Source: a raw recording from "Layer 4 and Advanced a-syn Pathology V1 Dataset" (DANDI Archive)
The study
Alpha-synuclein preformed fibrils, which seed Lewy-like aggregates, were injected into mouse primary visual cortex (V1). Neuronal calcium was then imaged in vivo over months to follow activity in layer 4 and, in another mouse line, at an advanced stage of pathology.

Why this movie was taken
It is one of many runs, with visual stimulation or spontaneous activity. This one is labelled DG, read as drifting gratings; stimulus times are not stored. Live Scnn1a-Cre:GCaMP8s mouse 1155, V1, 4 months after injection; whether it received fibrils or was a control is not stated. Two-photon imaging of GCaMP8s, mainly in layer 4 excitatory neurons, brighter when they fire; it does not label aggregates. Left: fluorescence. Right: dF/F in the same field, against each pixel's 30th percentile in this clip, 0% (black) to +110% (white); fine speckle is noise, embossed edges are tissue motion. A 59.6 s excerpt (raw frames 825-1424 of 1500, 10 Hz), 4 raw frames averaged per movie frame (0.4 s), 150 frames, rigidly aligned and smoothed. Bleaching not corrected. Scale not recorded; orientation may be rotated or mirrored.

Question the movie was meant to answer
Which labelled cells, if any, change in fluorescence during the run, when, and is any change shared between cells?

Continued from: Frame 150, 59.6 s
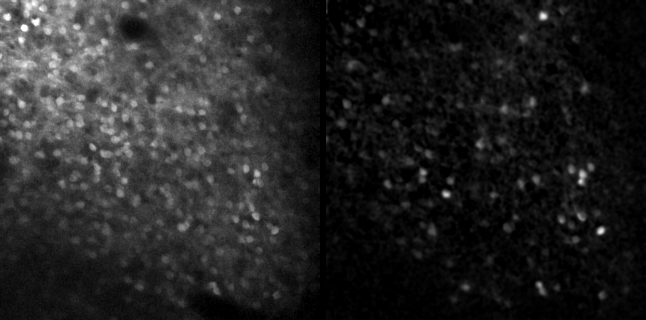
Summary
Layer 4 excitatory neurons normally receive visual input from the thalamus, amplify it through mutual connections and pass it to layer 2/3. Spikes admit calcium, which brightens GCaMP8s. Throughout this excerpt, small sets of neurons (about 5-27 of some 250 responsive cells at a time) became active, many held elevated calcium for seconds, and they gave way to others.

Scattered cells were active at 0.0 s. A different set took over by about 4 s, and widely separated cells joined nearly together at 8.0-8.4 s. That set shut down together at 18.0-19.6 s, when 14 of 18 active neurons lost more than half their signal. The tissue then moved, neuropil rose to its maximum at 21.2 s, and about thirteen neurons stepped up at 20.8 s, including one of a touching pair that dimmed together by 23.6 s. Side-edge neurons dominated from about 25 s to 38 s, then lower mid-field cells to 42 s. Recruitment at 54.0-54.4 s was partly shared, and staggered newcomers closed the excerpt. Field-wide neuropil rose and fell about every 4 s, mostly without visible displacement.

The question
Partly answered. Many individual neurons clearly change: the oval cell is strong at 0.0 s and fades after 2.4 s, the touching pair rises at 20.8-21.2 s, two side-edge cells stay high to 39 s (from 25 and 28 s), and two lower mid-field cells saturate at 40.0-40.8 s. Some changes are shared, best supported by near-simultaneous onsets at 8.0-8.4 and 54.0-54.4 s and the joint shutdown at 18.0-19.6 s. The joint step at 20.8 s is larger but coincides with movement.

The field-wide signal also carries a component of about 4 s. It appears in all four grating runs examined, from three mice, peaking within 0.6 s of the same time relative to recording start, but not in two spontaneous runs. It is probably tied to the stimulus, although stimulus times are not stored and one grating run has a stronger slower rhythm. The signal is larger where tissue is brighter, so stray screen light alone does not explain it; changing blood absorption, which gratings can cause in two-photon imaging (PMC12119086), could contribute. Onsets in single somata do not follow this cycle detectably, so individual grating responses remain unidentified. Without treatment identity, nothing follows about alpha-synuclein.

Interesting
1. Part of the first set returns: five of seven neurons active at 28.4-30.8 s were also active in the first 2.4 s, more overlap than shuffled traces give. It could be a tuned ensemble or a repeated stimulus; the resting cells do not match the opening seconds better than other periods, so a returning focal plane is not favoured. Confidence is high in the overlap, low in its cause. Test against stimulus logs over the full run.

2. Some somata stay bright for many seconds; eleven bouts last 10 s or more, longer than one grating cycle of about 4 s would predict. Repeated firing is likely, but slowed calcium clearance is possible. Confidence is high for the duration and low for the mechanism. Compare decay kinetics in fibril and control mice, with targeted electrical recording of spikes.

3. The active set shuts down just before tissue displacement, a neuropil surge and a new set at 20.0-22.4 s. Locomotion or arousal could link these, because most neurons dim before the image moves, but focus explains some of the later signal. Confidence is high in the order and low in the cause. Record running and pupil size alongside an activity-independent red label and volumetric imaging.

